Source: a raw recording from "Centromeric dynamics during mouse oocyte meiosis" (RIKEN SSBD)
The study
Confocal time-lapses of mouse oocytes, on SUMO, PIAS ligases, Sgo2 and PP2A at centromeres, and on centromeric cohesion.

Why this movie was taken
It is one of several recordings of oocytes expressing mNeonGreen-PIAS(dn)-Rec8f-CENP-C, a dominant-negative PIAS tethered to kinetochores through what is, by its name, a cleavable Rec8 fragment. Rec8 is the meiotic cohesin subunit that separase can cut. Companion movies use a non-cleavable version (nc), apparently for comparison. The file name does not mention PIAS; the construct is taken from the caption. Left panel: green is mNeonGreen on the fusion, magenta is H2B-mCherry (chromosomes), a maximum projection of 10 planes 2.6 µm apart, so depth is lost. Right panel: transmitted light, middle plane only. 0.119 µm per pixel, 30 µm field; 161 frames about 5.86 min apart, 0 to 937.1 min. The stage at the first frame is not recorded. Whole-field jumps are probably re-centring. Images are smoothed, gamma 0.8, with one fixed contrast per channel, so a weak channel may show mostly background; bleaching is uncorrected. One frame is missing and black.

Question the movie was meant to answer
How do the chromosomes and any green signal on them behave over time in an oocyte carrying the cleavable fusion?

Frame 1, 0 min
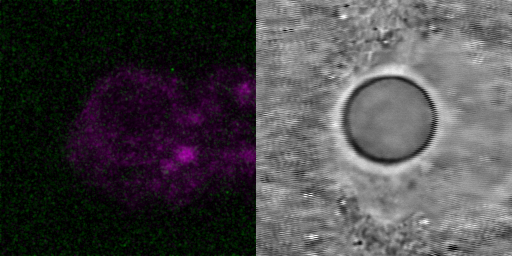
The mouse oocyte is still arrested in prophase of meiosis I, its germinal vesicle intact. Transmitted light shows a smooth nucleus in granular cytoplasm, holding one spherical nucleolus about 11 µm across. H2B-mCherry is concentrated in a shell around the nucleolus, with lobes and brighter clumps reaching outward from it, and little signal in the rest of the nucleoplasm; the clumps are probably clustered pericentromeric heterochromatin. This resembles the surrounded-nucleolus configuration, which in mouse oocytes accompanies transcriptional shutdown and readiness to resume meiosis (PMC10380668). No separate condensed bivalents are visible, and part of the nucleus lies outside the field.

Normally, Cdk1 activation breaks down the nuclear envelope, the chromosomes condense, and a spindle aligns the bivalents. Rec8 cohesin along the arms holds homologues together until APC/C-activated separase cuts it at anaphase I. Sgo2 recruits PP2A to keep centromeric Rec8 dephosphorylated and resistant to separase, so sister chromatids stay paired until meiosis II.

The fusion uses CENP-C to place dominant-negative PIAS at kinetochores, where it should interfere with local SUMO ligation. If separase cuts the Rec8 linker, mNeonGreen-PIAS(dn) should leave the kinetochores at about anaphase I, so signal loss could report cleavage there and also end the local interference.

For now no centromeric foci rise above noise. The faint diffuse signal is lower in the nucleus than in the cytoplasm, so some fusion may already be made but kept outside the envelope, although autofluorescence could contribute; the isolated speck beside the nucleus is not evidence of a kinetochore.

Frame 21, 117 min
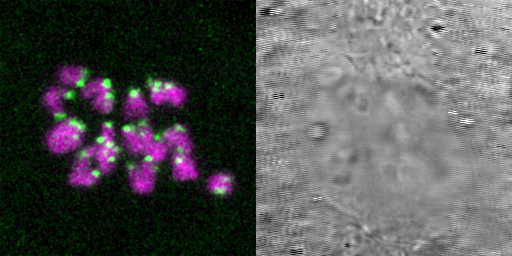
The oocyte has resumed meiosis and entered early prometaphase I. H2B-mCherry chromatin was already drawing into patches at 53 to 59 min, with the nucleolus intact. At 64 min the nuclear outline is still traceable, but by 70 min it has gone and only a vesicle a few micrometres across remains of the nucleolus. Germinal vesicle breakdown therefore falls between about 59 and 70 min, as expected if Cdk1 has been activated. The chromatin then shortens from threads into compact, mostly separate bodies, probably bivalents, not yet aligned on a plate. A granule-poor area still marks the former nucleus.

The envelope appears to have kept mNeonGreen-PIAS(dn)-Rec8f-CENP-C from the chromosomes. Up to 59 min its diffuse signal stays lower in the nucleus than in the cytoplasm; the difference narrows at 64 min and is gone by 70 min, when the first faint foci appear on the chromosomes. The foci are bright, discrete dots by 82 min and level off by about 88 min, several close together, consistent with kinetochore loading. The cytoplasmic signal also rises slowly before breakdown, so continued translation contributes too, and cytoplasmic autofluorescence may exaggerate the nuclear contrast. Persistence of the foci suggests that most of the Rec8 linker is uncut, as expected before separase activation; they are the baseline for any later loss.

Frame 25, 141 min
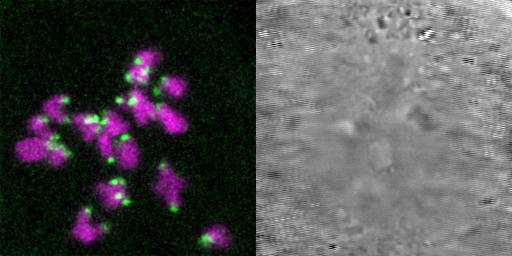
The bivalents are spreading apart in prometaphase I while remaining unaligned. Up to 123 min they keep roughly the same compact grouping; from 129 min, gaps open and the set becomes a wider, branched array, with one bivalent still lying apart. In other mouse oocytes, microtubules growing from several organising centres push chromosomes outward before the spindle becomes bipolar. That probably drives this spread, although microtubules are unlabelled and the projection hides depth.

Several peripheral bivalents carry their PIAS(dn) foci facing the group, arms outward, as expected if kinetochores engage inner microtubules while arms are pushed away. U-shaped bodies with a focus at each tip support the bivalent reading: mouse centromeres sit at chromosome ends, so homologues appear joined farther along their arms. One bivalent has foci at opposite ends by 129 min, perhaps under opposing pulls, but this is not proof of stable biorientation.

The foci persist without homologue separation, so there is no sign yet of linker cleavage.

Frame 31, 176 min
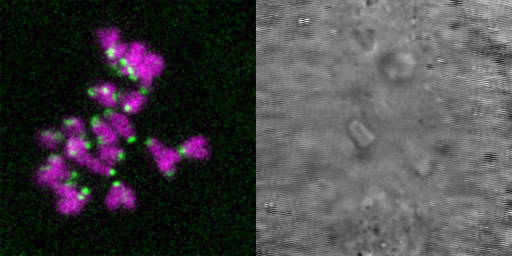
The oocyte is still in prometaphase I, but outward spreading has given way to partial gathering. The outlying bivalent closes from roughly 8 to 3.5 µm (projected) of its nearest neighbour, fastest after 158 min. Its PIAS(dn) foci lead and its arms trail, suggesting microtubule-based pulling at kinetochores, although its neighbour also shifts.

Between 146 and 164 min many bivalents form a curved file, several with foci along one edge. This could be part of the ring-like prometaphase belt described in other mouse oocytes, but projection may create the curve. Transmitted light shows one rod-shaped bivalent in the middle plane throughout. From 158 min it has foci toward opposite ends and keeps a similar tilt, and a parallel neighbour resolves beside it at 164 min. Both are probably under opposing pulls as the spindle becomes bipolar, rather than being separating homologues.

Other axes still vary and there is no plate. The kinetochore foci persist, giving no sign of linker cleavage.

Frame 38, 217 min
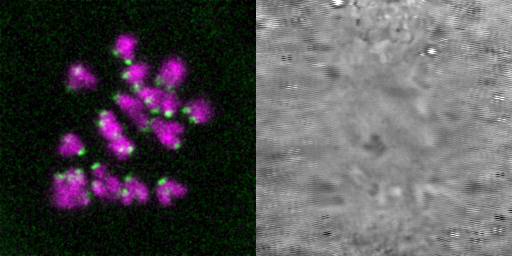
The oocyte is still in prometaphase I, with kinetochores and microtubules probably re-sorting the bivalents rather than steadily compacting them. The two outer bivalents move in toward the group, the nearer mostly between 187 and 205 min; the farther keeps its PIAS(dn) foci inward, consistent with kinetochore-led pulling. Meanwhile another bivalent leaves the group by 199 min and stays isolated, and the crowded set loosens.

Several central bivalents now share one tilt, with foci at opposite ends. This is the tilt of the earlier rod-shaped bivalent, suggesting a common spindle axis and growing bipolar tension, although projection could align bodies at different depths. Many peripheral bivalents still face the group with their foci, so biorientation looks incomplete and there is no plate.

The curved file noted at 176 min has broken up, which weakens its reading as a stable prometaphase belt; a lower row from 199 min is equally ambiguous. The foci persist without homologue separation, giving no sign of linker cleavage.

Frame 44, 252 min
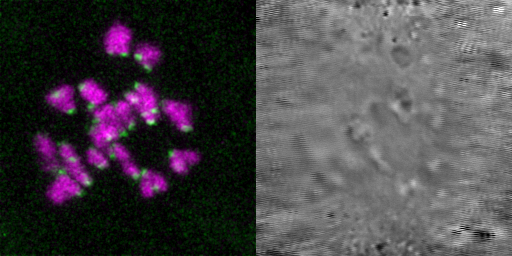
The oocyte remains in prometaphase I, about three hours after germinal vesicle breakdown, with its bivalents still exchanging positions without forming a plate. This is consistent with kinetochores repeatedly gaining and losing microtubule attachments, which in other mouse oocytes takes hours to settle. The central rod-like body resolves into two bivalents by 223 to 228 min. Each has PIAS(dn) foci toward opposite ends, and by 234 min one joins the upper group, so this is neighbours parting rather than homologues separating.

Two upper bivalents come together and sit clear of the group by 240 min, then lie apart at 252 min with foci still facing it, probably not yet bioriented. Beneath them, other bivalents form a slanting file at 240 to 246 min that breaks up by 252 min, another transient arrangement.

Several lower bivalents are now narrow and elongated along the shared tilt, some with foci near both ends, which strengthens the case for a common spindle axis with tension on part of the set. Kinetochore foci persist, giving no sign of linker cleavage.

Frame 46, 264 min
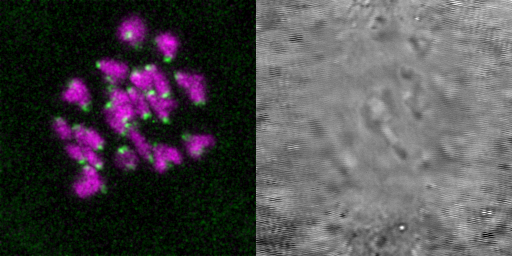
The oocyte is still in prometaphase I, but more of its bivalents now appear to be coming under opposing pulls along one axis. The crowded centre, poorly resolved at 252 min, loosens by 258 min and by 264 min shows several roughly parallel bivalents, some with PIAS(dn) foci toward both ends. Their tilt matches the slender bivalent below them, also visible as a rod in transmitted light. This further supports a common bipolar spindle axis, although neighbours overlapping in projection make some focus pairings uncertain.

An outer bivalent beside the centre also changes: its clearest focus is at the lower end at 252 min and the opposite end at 258 min, with foci at both ends by 264 min. It may be biorienting, or simply rotating in depth. The two outermost upper bivalents remain apart, so congression is incomplete and there is no plate.

Kinetochore foci persist without homologue separation, giving no sign of linker cleavage.

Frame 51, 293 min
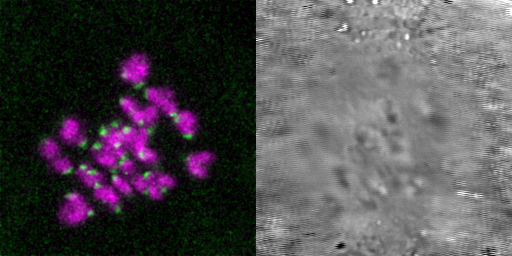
The oocyte is still in prometaphase I, with tension along the shared axis reaching more of its bivalents. The crowded lower group near the edge resolves by 269 min into slender, roughly parallel bivalents, several with PIAS(dn) foci near opposite ends. The outermost of these becomes two-lobed from 281 min, with foci at its far ends. It is probably one bivalent stretched about a remaining arm connection, because the span between foci rises from about 4.7 to 5.6 µm and then falls back. However, two neighbours end to end cannot be excluded.

The upper bivalents begin regrouping: two meet by 269 min, part around 287 min and line up again by 293 min, suggesting attachments that are still being revised. The centre remains crowded, and several outer bivalents still face the group with their foci, so biorientation looks incomplete and there is no plate.

Kinetochore foci persist without coordinated homologue separation, giving no sign of linker cleavage.

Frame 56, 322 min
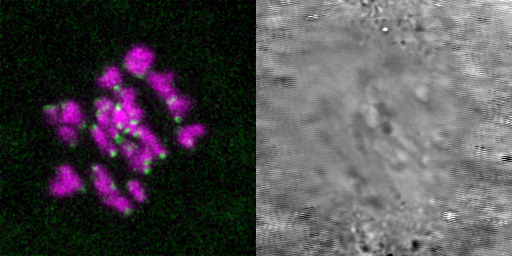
The oocyte is still in prometaphase I, but its central bivalents are being drawn further into line, probably as more homologous kinetochores come under opposing pulls. The centre stays crowded through 305 min, then opens. By 316 to 322 min it shows slender bivalents sharing the earlier tilt, several with PIAS(dn) foci near opposite ends. Rod- and streak-like contrast in transmitted light follows the same axis, though chromosomes and spindle fibres cannot be told apart there.

The upper pair part by 299 min and line up end to end again by 316 min, so attachments probably remain changeable. Several large outer bivalents stay peripheral, and there is no plate.

The two-lobed body shows a clear gap between its lobes at 305 and 310 min, which weakens the single stretched bivalent reading. Two neighbours, or an isolated early homologue separation, are possible; a thin connection could be undetected. Kinetochore foci persist without coordinated separation, giving no sign of linker cleavage.

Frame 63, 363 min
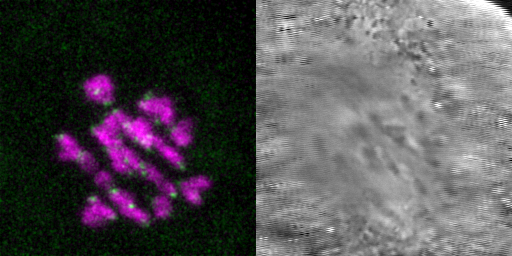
The oocyte is still in prometaphase I, but its chromosome set is now more ordered, probably because more homologous kinetochores have come under opposing spindle pulls. The crowded centre draws into slender, parallel bivalents by 334 to 340 min, and this order lasts to 363 min. A side bivalent cluster turns onto the same axis by 340 min, with PIAS(dn) foci near its ends, and then narrows in the middle, suggesting that late biorientation is reaching the periphery.

Congression is still reversible: a body at the lower end of the central group moves clear by 340 min, and the rounded uppermost bivalent remains outside. There is no compact plate.

The two-lobed body alternates between a rod and visibly separate lobes, which weakens the suggestion of early homologue separation but does not exclude two neighbours. Foci dim at 351 min, are clearer at 357 min and look weaker again at 363 min. That fluctuation, without coordinated homologue separation, is not evidence of linker cleavage.

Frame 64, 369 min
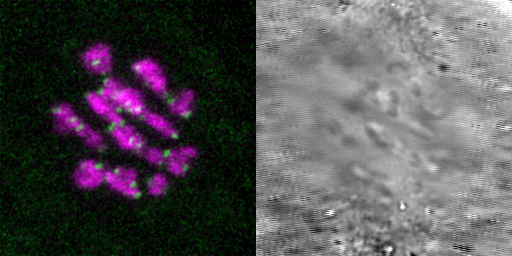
The oocyte is still in prometaphase I, with probable biorientation now extending to an upper peripheral bivalent. After the shared shift of the whole set is discounted, this bivalent changes within one interval from a bent, broad body into a straight one on the common axis, with PIAS(dn) foci near both ends. Opposing kinetochore pulls would explain this, though rotation in depth could contribute.

The central file now resolves into bivalents lying end to end, with foci clustered where they meet. These junctions are therefore probably neighbouring kinetochores rather than separating homologues. Order is not gained everywhere: a slender lower bivalent becomes shorter and broader, and the lower right bivalent moves about 1 µm inward against the central file, while the rounded uppermost one stays outside. There is no plate.

Kinetochore foci are clearer again than at 363 min, so that weakening was not lasting loss of the fusion. With no coordinated homologue separation, there is still no sign of linker cleavage.

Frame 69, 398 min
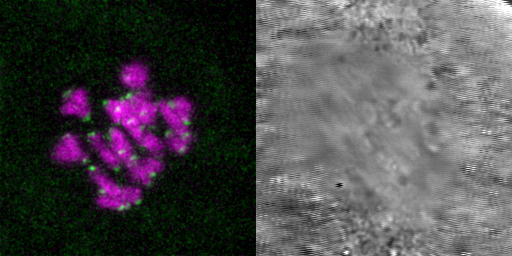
The oocyte is still in prometaphase I, and its kinetochores and microtubules are probably still remodelling attachments about 5.5 hours after germinal vesicle breakdown. Part of the order seen at 369 min is lost. The upper end of the central group rounds into an unresolved cluster by 381 to 387 min, while slender bivalents below it keep a roughly common tilt, with PIAS(dn) foci near opposite ends.

The elongated body on the left flank separates into two between 392 and 398 min. Its slender part joins the central group with a focus near each end, and its broad part stays outside with its clearest focus facing the group. These are probably neighbouring bivalents parting, so a narrowed outline there is weak evidence for biorientation at the periphery.

Other outer bivalents gather: the rounded uppermost one meets the central cluster, the small lower one joins its neighbour by 398 min, and the right-hand pair closes up. There is still no plate. Kinetochore foci persist without coordinated homologue separation, giving no sign of linker cleavage.

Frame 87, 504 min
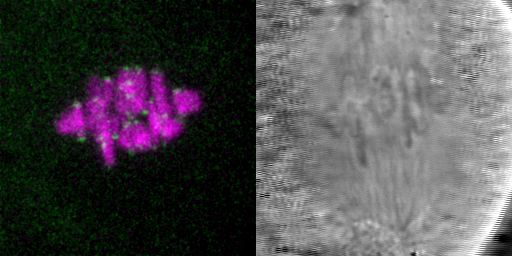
The oocyte has gathered its scattered bivalents into a metaphase I-like plate, roughly seven hours after germinal vesicle breakdown. The common bivalent axis turns between 416 and 433 min, and most of the compaction comes with it: the set shortens along the spindle from about 17 µm at 428 min to 11 µm at 439 min while staying about 19 µm wide. It thickens again to about 13.5 µm at 457 min, as the last outlying bivalents join and some rods project, and settles near 10 µm from 474 min. Transmitted light shows fibres along the axis by the turn, converging toward a pole from 445 min, so the bipolar spindle inferred earlier is now directly supported. Opposing kinetochore pulls and pushing on the arms would explain so fast a collapse, although a turn in depth could add to it.

From 469 min the outermost bivalent on one flank has PIAS(dn) foci near both poleward corners and arms bulging outward. It is probably bioriented, so foci facing the group were not reliable evidence of poor biorientation earlier.

At 504 min a slender rod projects poleward without a clear focus at its tip, possibly a tilted or transiently displaced bivalent. Foci persist without coordinated homologue separation, giving no sign of linker cleavage. They are dimmer than at 400 min, a gradual decline that bleaching could explain.

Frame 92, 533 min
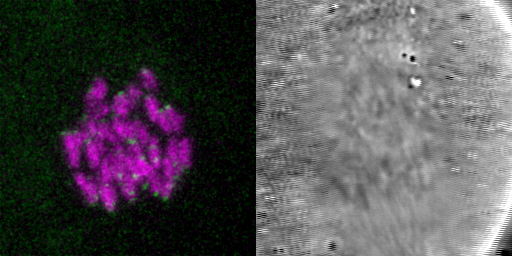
The oocyte appears to have just entered anaphase I, about 7.5 hours after germinal vesicle breakdown. The plate persists through 527 min, only rocking with its spindle. By 533 min the chromosome set has lengthened along the spindle from about 12 to 17 µm, narrowed slightly across it, and opened into smaller bodies at both poleward edges. Separase cutting arm cohesin would let homologues part this abruptly. A tilted or disrupted plate could also look rounder, and there are not yet two distinct chromosome groups.

PIAS(dn) foci are about as bright and as many at 533 min as at 527 min. If this is anaphase onset, arm cohesin has given way while most of the kinetochore-tethered linker is still uncut or its products have not yet left. Some leading bodies lack a clear focus at their poleward tips, where kinetochores would be expected, but others have one, so the gaps are better explained by depth and weak signal than by loss.

The slender rod shows a tip focus at 510 and 521 min, so its missing focus at 504 min was a detection gap; kinetochore-led stretching or displacement of a bivalent is likely.

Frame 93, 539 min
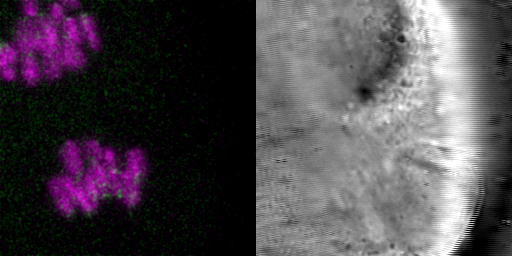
The oocyte is now clearly in anaphase I, which confirms the tentative reading at 533 min. Within one interval the chromosomes have become two compact groups with an empty gap of about 6.5 µm between them; the centres of their visible parts lie roughly 17 µm apart, with one group cut by the field edge. Separation this abrupt and collective fits separase removing arm cohesin, letting kinetochore pulling and probably spindle elongation carry homologues apart.

PIAS(dn) foci have dimmed sharply within this one interval, to roughly half of their 533 min level above noise, and most chromosomes lack a clear poleward focus. The step is too fast for gradual bleaching, so cleavage of the Rec8 linker may have begun. It is not specific proof, because a sister recording of an oocyte with the non-cleavable fusion also loses about half of its focus brightness as homologues part. Each chromosome's movement, tilt and depth during anaphase therefore probably account for much of the drop, and only what the foci do afterwards can separate cleavage from these effects.

Transmitted light shows a dark arc and oblique streaks near the cell edge. They might be early cortical furrowing, but the field has jumped and no polar body is recognisable.

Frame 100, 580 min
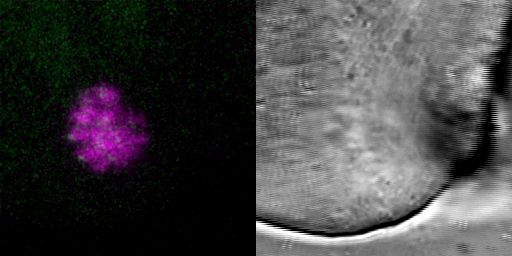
The oocyte goes from anaphase I into cytokinesis. The early furrowing suspected at 539 min is confirmed: the cortex indents between the two chromosome groups at 545 min, and by 551 min a deep cleft separates two rounded lobes, each holding one group. This is what an actomyosin ring tightening over the spindle midzone would do, and one lobe is probably the forming first polar body, though both reach beyond the field and their sizes cannot be compared. The groups move from about 17 to at least 23 µm apart by 551 min. Complete abscission is not shown.

After re-centring, the group followed to 580 min is probably the egg's, though its lobe is not certain. It packs into a roughly 9 to 10 µm mass by 574 min, with arms no longer distinct, consistent with clustering after anaphase, although tilt could contribute.

PIAS(dn) foci keep fading after the groups have parted, from about half of their plate-stage brightness at 545 to 551 min to about a quarter at 562 to 574 min. This continued fading fits progressive linker cleavage; in mouse oocytes Rec8 right at the centromere lasts until late telophase I before it is cut (PMC8629431). The diffuse cytoplasmic mNeonGreen, out of view from 539 to 551 min, returns at about its plate-stage level, so it reports re-exposed cytoplasm rather than a visible pool of released fusion.

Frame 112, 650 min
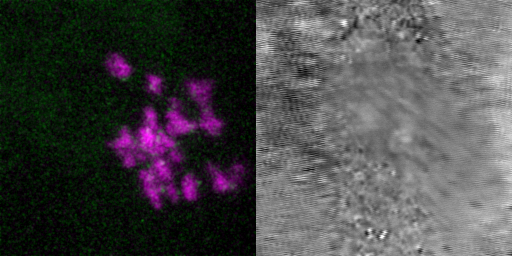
The egg's chromosomes leave their post-anaphase cluster and enter what is probably prometaphase II, without re-forming a nucleus. They flatten into a crescent about 13 µm long by 615 min, its convex side facing the egg interior and some arms trailing toward the cortex. The crescent loosens at 627 min and breaks up quickly: by 638 min separate bodies span about 25 µm. At 650 min they remain scattered and form no plate. This timing, about 100 min after anaphase onset, is close to other mouse oocytes, where a clustered interkinesis of about 40 min precedes individualisation and chromosomes can then stray up to 15 µm from the centre (PMC6680117). The scatter is therefore no evidence by itself of lost centromeric cohesion.

Granule-poor cytoplasm lies between the crescent and the cortex, and fibres show there by 638 min, so microtubules of a reorganising spindle probably pull the chromosomes apart. The large lobe around them, with a small rounded profile at its edge, supports this being the egg's group.

PIAS(dn) foci brighten for a while on the packed chromosomes at 592 to 621 min, many along the convex, interior-facing edge, reaching about half of their plate-stage brightness, then become faint and sparse as the chromosomes scatter. Kinetochores crowding together in projection would explain this, so it is probably residual fusion seen more clearly rather than renewed loading. Linker cleavage therefore looks incomplete at this stage.

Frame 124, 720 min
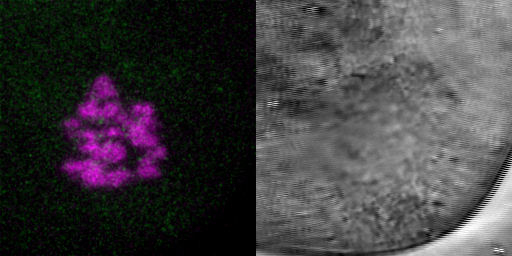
The egg is in probable prometaphase II and draws its scattered chromosomes back together, most likely as kinetochores engage the new spindle. The bodies range over about 18 µm at 650 min, become a round array of separate bodies about 14 µm across by 674 min, and crowd into a roughly 13 µm group by 709 to 720 min. At 674 to 685 min many chromosomes are elongated along the same direction as fibres in transmitted light, suggesting alignment along spindle microtubules. Stragglers on both sides join by 709 min.

This recovery makes transient prometaphase dispersal a better account of the scatter than wholesale loss of sister cohesion, although overlap prevents counting dyads or excluding some single chromatids. There is no narrow plate; the broad group could be incompletely congressed or a plate seen obliquely.

A second H2B mass at the field edge from 674 to 697 min is probably polar-body chromatin, supporting this being the egg's set. PIAS(dn) foci remain faint and scattered, with no sign of reaccumulation.

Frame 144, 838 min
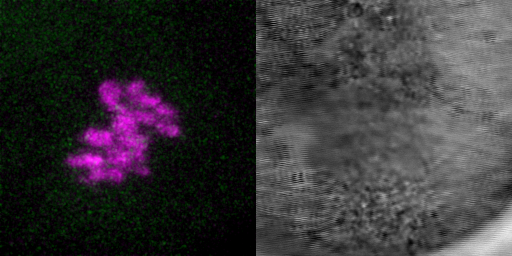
The egg is still in probable prometaphase II about five hours after anaphase I onset, with kinetochores and spindle microtubules repeatedly rearranging its chromosomes without holding a narrow plate. In other mouse oocytes this congression takes about 70 min (PMC6680117); here individualised chromosomes have failed to hold a plate for over three hours. The group at 720 min loosens and branches by 761 to 797 min, then crowds into an oblique, jagged band about 13 µm across by 838 min. Fibres stand out in transmitted light at 820 min, so a spindle persists and its absence is unlikely to explain the poor alignment.

One small H2B body lies clear of the group in most frames from 732 to 779 min, its edge usually 2 to 3 µm away, and two lie on that side at 791 to 814 min. None is separate at 838 min, through rejoining or leaving the imaged depth. Each carries only about 0.6 of the projected H2B signal of chromosomes isolated at 638 to 697 min, although H2B in the main group has not dimmed; the two together match roughly one such chromosome. That is what single chromatids, which cannot biorient, would show, although misattached dyads seen end-on or deeper could also look small. It weakens my 720 min preference for simple transient dispersal.

PIAS(dn) foci are now close to noise, with no reaccumulation. No collective separation suggests anaphase II.

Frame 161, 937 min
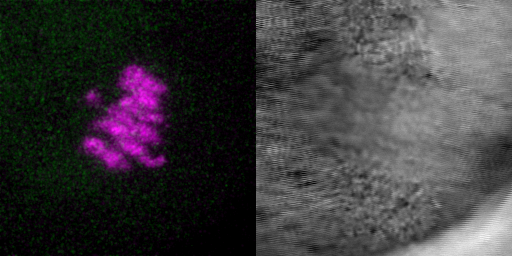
The egg ends the movie, nearly seven hours after anaphase I onset, in prometaphase II or a poorly aligned metaphase II. Its spindle gathers most chromosomes into an upright but uneven plate about 8 to 9 µm thick, with many bodies elongated along the transmitted-light fibres, as expected under kinetochore tension.

Alignment keeps failing for a few chromosomes. One small H2B body lies about 8 µm from the group's centre at 849 to 855 min, is back against the group at 861 min, lies about 12 µm away toward one pole at 867 to 873 min, and is at the group again by 884 min. Small separate bodies reappear at 902 to 937 min. If this is one body, it makes repeated pole-directed excursions and returns, which fits unstable attachment; in mouse eggs with partly degraded Rec8, single chromatids leave the equator and many are carried back (PMC9858517). The stray bodies are again smaller in H2B signal than earlier isolated chromosomes. This further favours limited loss of sister cohesion, but a misattached dyad remains possible.

PIAS(dn) foci stay barely above noise, consistent with lasting linker cleavage. There is no anaphase II, as expected of unfertilised eggs. Whether the fusion caused the misalignment cannot be told from this egg.

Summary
Meiosis I requires kinetochores to biorient homologues while arm cohesin holds them together until separase acts. This oocyte began in prophase arrest, its chromatin gathered around the nucleolus, and broke down its germinal vesicle between 59 and 70 min. PIAS(dn) foci then appeared on the condensing bivalents and were bright by 82 to 88 min. During a long prometaphase I, bivalents spread, regrouped and increasingly shared one axis (clear at 369 min), probably as opposing microtubule pulls developed. The axis turned at 416 to 433 min, the set collapsed along the spindle by 439 min, and a compact plate was settled by 474 min.

Anaphase I began around 533 min, and two separate groups were clear at 539 min as the foci weakened sharply. A deep cleft divided the lobes by 551 min, probably forming the first polar body. The followed group, probably the egg's, clustered without re-forming a nucleus. It scattered at 627 to 650 min, then largely regathered on what is probably the second spindle. At 937 min it remained in prometaphase II or poorly aligned metaphase II, without anaphase II.

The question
The movie answers the descriptive question well. Kinetochore foci persist on bivalents throughout prometaphase I and the plate stage, declining only gradually. They are undiminished at 533 min, when homologues begin to part, then lose about half their brightness by 539 min and more by 562 min. They brighten briefly on the packed chromosomes at 592 to 621 min, probably because kinetochores crowd together, and fade to near noise by about 700 min.

The companion movies say which part of this is informative. Three oocytes with the non-cleavable fusion also dim at anaphase I, but then keep foci at roughly a third to a half of their plate-stage level for hours; a second cleavable oocyte fades to near noise, as here, to about an eighth. The lasting loss, more than the drop at 539 min, therefore supports separase cutting the Rec8 linker. It looks incomplete at first and finishes late, in keeping with centromeric Rec8 being cut only in late telophase I (PMC8629431). In meiosis II most chromosomes regather, but a few stay misaligned. The fate of centromeric cohesion and any effect of PIAS(dn) remain untested without oocytes lacking the fusion.

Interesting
1. Small H2B bodies leave the meiosis II group repeatedly from 732 min to the end, once lying about 12 µm away toward one pole and returning. They carry about 0.6 of the H2B signal of chromosomes isolated earlier. They could be single chromatids released by weakened centromeric cohesion. Confidence is moderate at best: depth affects the signal, misattached dyads could look similar, and the second cleavable egg that I examined shows no such bodies in the same period, so they may be particular to this egg. Centromere counts in chromosome spreads, compared with nc and control eggs, would test this.

2. Many bivalents share an axis, with foci near both ends, for well over an hour before a plate forms, and the set then collapses along the spindle within about 12 min as the axis turns. Biorientation may therefore precede congression, with spindle reorganisation a separate step. In the usual mouse scheme, spindle elongation stretches the bivalents, which then align at the equator (PMC12457643). The order is convincing but the tension is inferred. Three-dimensional kinetochore tracking with labelled microtubules, plus cold-stable fibre staining, would test it.

3. The fusion seems to wait in the cytoplasm. Diffuse mNeonGreen is lower inside the nucleus than outside until 59 min, evens out by 70 min, and foci appear at once; three companion oocytes whose envelopes broke down at different times do the same. Envelope exclusion now explains the delay better than late expression, although autofluorescence may exaggerate the contrast. Holding oocytes in prophase arrest, with and without an added nuclear localisation signal and beside uninjected oocytes, would test it.

